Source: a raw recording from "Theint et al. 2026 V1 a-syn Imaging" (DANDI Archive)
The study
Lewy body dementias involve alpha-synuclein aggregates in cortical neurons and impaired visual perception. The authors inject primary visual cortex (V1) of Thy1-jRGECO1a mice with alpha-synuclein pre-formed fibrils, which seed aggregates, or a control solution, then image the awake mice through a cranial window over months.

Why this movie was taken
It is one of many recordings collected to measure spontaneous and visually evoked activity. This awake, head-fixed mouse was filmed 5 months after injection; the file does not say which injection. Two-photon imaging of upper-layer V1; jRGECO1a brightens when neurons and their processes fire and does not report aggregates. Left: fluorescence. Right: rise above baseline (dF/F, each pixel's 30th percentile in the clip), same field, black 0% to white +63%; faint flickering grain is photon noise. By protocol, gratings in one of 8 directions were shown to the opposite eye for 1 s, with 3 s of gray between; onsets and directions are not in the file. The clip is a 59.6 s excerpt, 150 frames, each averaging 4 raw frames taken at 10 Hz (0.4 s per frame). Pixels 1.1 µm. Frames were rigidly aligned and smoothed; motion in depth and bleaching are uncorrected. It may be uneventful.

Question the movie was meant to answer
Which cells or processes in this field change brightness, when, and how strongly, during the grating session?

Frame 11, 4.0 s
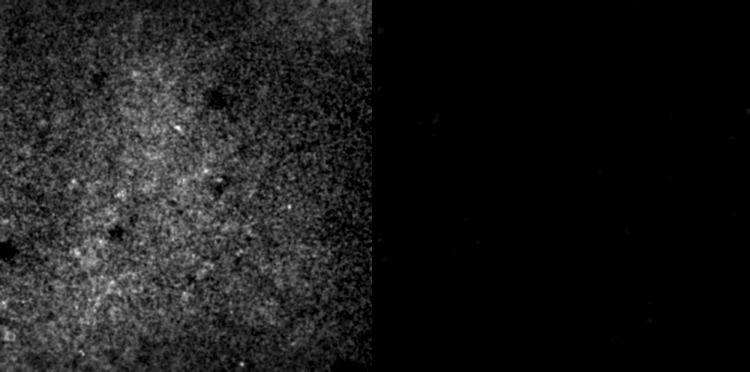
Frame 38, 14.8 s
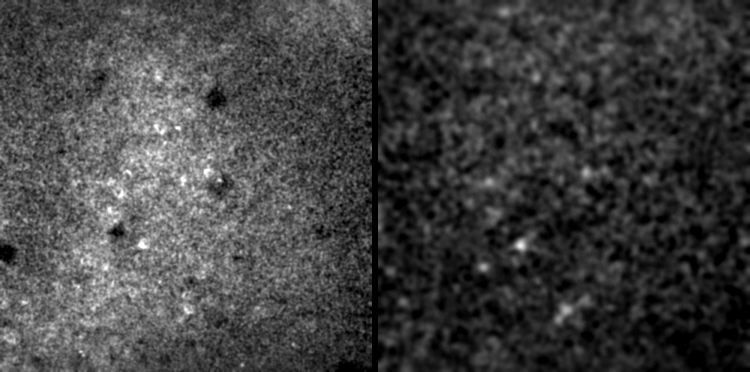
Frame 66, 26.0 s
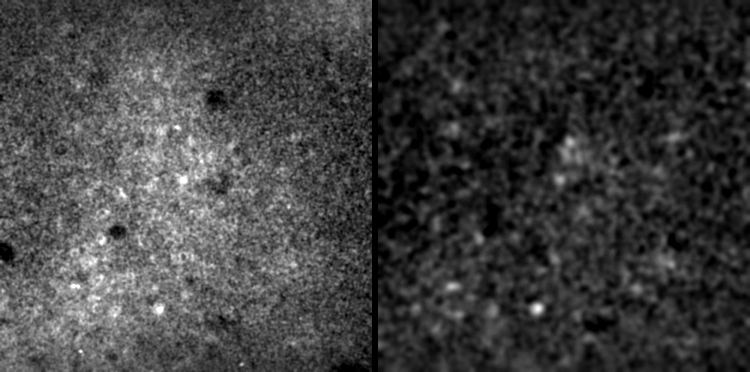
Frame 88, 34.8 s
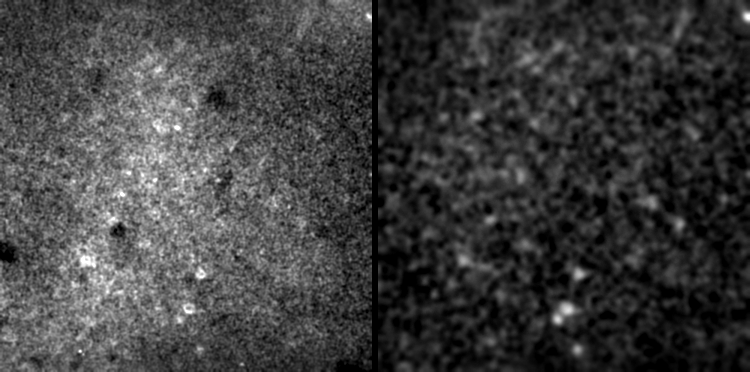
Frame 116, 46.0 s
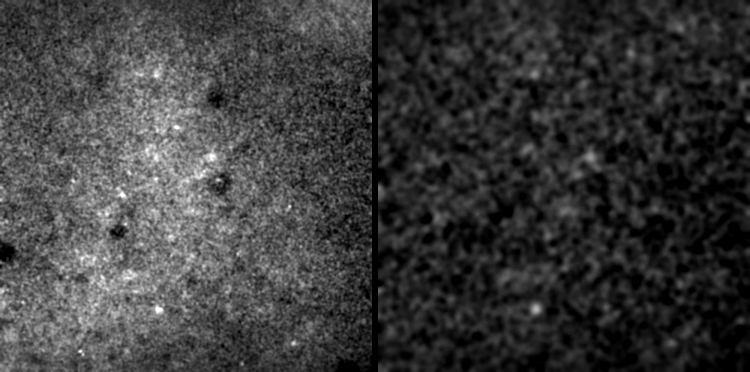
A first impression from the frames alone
The depth and length of the neuropil dips seem to repeat 32 s later, like the cell sets. Seen: the field is near or below baseline at 3.6-4.0 and again at 35.6 s, at 13.6 and 44.0 s, at about 16.0 and 47.6 s, and at 23.6-24.0 and 55.6-56.0 s. The quiet is milder at 8.4 and 40.8 s, and at 20.4 and 52.4 s. The kymograph's widest dark bands (about 3-5, 12-14, 23-25, 35-37, 43-45 and 55-56 s) pair up roughly in the same way. The notes treat the undershoot as a generic lull after each beat. Inference: its size may depend on which stimulus came before, for example through direction-dependent suppression or through how much shared input is withdrawn. A stimulus-locked non-neural cause (pupil or eye movement, blood volume, screen light) would also repeat. Each dip is seen only twice and was compared by eye on a display that clips values below baseline.

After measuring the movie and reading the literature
Cortex-wide dips are real; 32-second repeat unproven
In one mouse's visual cortex the whole imaged field dims briefly after most bursts of activity (12 of 14), but the depths of these dips are not shown to repeat every 32 seconds as the active cells do: they match better at 20 seconds, and the repeat was found in none of five other movies.

The claim that dip size repeats at 32 s did not pass its direct test: six pairs, r=0.70, p=0.16, p=0.83 corrected across eight lags, and 0 of 5 other movies show it. Tests that need stimulus logs, pupil and running records, or a calcium-independent dye cannot be run here.

What is seen is a short, field-wide fall in fluorescence after most beats of activity: 12 of 14 dips go below -5%. With somata and vessels masked, neuropil ranges from +13.7% to -16.6% about its median, and a 4 s cycle carries 55% of variance. Gratings came every 4 s by protocol, so the dips are probably stimulus-locked (inference). The swing grows with local brightness, as calcium, absorption or gain would make it and stray screen light would not. Lateral motion does not explain it; motion in depth and blood are not excluded.

The cells show that a 32 s repeat is detectable. Their active patterns correlate at 0.35 at 32 s and at most 0.09 at any other lag, which implies a fixed cycle of eight stimuli.

The dips behave differently. The reader's pairs look alike, but the deepest, -16.6% at 4.0 s, returns as -10.6%. Depth matches better at 20 s (r=0.77, p=0.003; corrected 0.018) and also at 12 s. Knowing the first pass predicts the second worse than the mean does, and cell-set similarity does not predict dip similarity.

One result keeps the idea alive. The four shallowest dips form two 32 s pairs (8.8/40.4 and 20.8/52.0 s). Corrected for hindsight, p is 0.027, or 0.074 when the truncated last dip is included. Shallow dips at positions two and five of eight would also yield the 12 and 20 s matches. An alternation near 10.5 s fits similar numbers, and one minute cannot separate it from the third harmonic of 32 s.

The most useful other movie is rec_16235797, whose cells repeat at 32 s and whose dips do not (r=-0.46). The rest show no firm 32 s cycle in cells and say little. Power is about 54% for a moderately strong effect, so absence is not shown either.

Frame averaging and alignment should not create the dips, and display clipping was bypassed; the short excerpt is the main limit. Grating-driven, direction-informative V1 neuropil is known (PMC5519560), and grating-evoked non-calcium dimming is known (PMC12119086). The source paper could not be opened. The dips are real and ordinary in kind; a direction-dependent dip depth is possible but unproven, about 0.17.

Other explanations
1) Direction-dependent dip depth, about 0.2. For: cells imply a fixed ~32 s stimulus order (inference); shallow positions 2 and 5 of eight in both passes would also create the 12 and 20 s matches. Against: direct test p=0.16, Mantel null, first pass predicts the second worse than the mean, no replication. Needed and not possible here: stimulus log and the full 150 s recording.
2) Free ~0.1 Hz vasomotion or arousal rhythm, about 0.12. For: dip-depth period 10.5 s and residual peak 0.10 Hz. Against: that component is small outside dip frames (0.46 vs 2.72%), so not a plain additive oscillation; at 0.094 Hz the contrast is milder (1.18 vs 2.36%). Needed and not possible: vessel diameter, pupil and running records.
3) Haemodynamic occlusion producing the repeat, about 0.04. For: lumens dip too; GFP fluorescence falls on gratings in V1. Against as sole cause: dips of 10-17% recovering within ~1 s look too large and fast (inference). Lumens are floor-clipped and hold out-of-focus neuropil, so they do not decide. Needed and not possible: a calcium-independent fluorophore.
4) Additive screen light: rejected as main cause; slope rises with brightness from 0.76 to 1.40, 0.48 in lumens.
5) Motion in depth, about 0.04: vessel-structure correlation falls slightly in dips (0.882 vs 0.897 in beats; r=0.42 with brightness). Lower signal explains this as easily; not excluded.

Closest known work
Nearest opened: PMC5519560 (passages). Same: V1 layer 2/3 neuropil responds to gratings strongly, reliably and coherently over at least 200 µm, and neuropil patches discriminate directions. Differs: OGB/GCaMP6s, two directions, response strength rather than post-beat dips. Left as new, if it were real: dip depth set by the preceding direction.
PMC12119086 (opened, passages). Same: non-calcium dimming to gratings in V1 under two-photon imaging, neuropil and vessel ROIs similar. Differs: GFP and GRAB sensors, no 32 s sequence.
PMC11002944 (abstract only): activation and depression of neural and haemodynamic responses to microstimulation and visual stimulation in V1. Not opened.
PMC8643497 (abstract only): cortical circuit dysfunction in an alpha-synuclein seeding model. Not opened.

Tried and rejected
Processing as the cause: the right-panel display clips below baseline, so traces were re-extracted from the left panel. Averaging 4 raw frames (exactly ten frames per nominal 4 s) and rigid alignment should not create brightness dips (inference); the excerpt limits the comparison to six full pairs; an uncertain dark offset (3 subtracted, brightness intercept near 21) could make the percentages too small but would not reorder dips. Drift is about 1%.
Also tried: additive light; xy motion; beat height (r=0.12); active-cell count (r=-0.30, n=14); cell-set similarity (null). Residual waveform after removing the mean cycle: 32 s r=0.20, p=0.067; 20 s p=0.02; 12 s p=0.045. Five cycle offsets: main 32 s p 0.15-0.45; pooled 12/20/32 s p 0.002-0.026, lags chosen after seeing the data. A 10-10.7 s sine fitted to the first pass correlates with the second (r 0.67-0.72) but has RMSE 3.2-3.9, also worse than the mean; a 20 s lag does slightly better than the mean (2.4 vs 2.5).

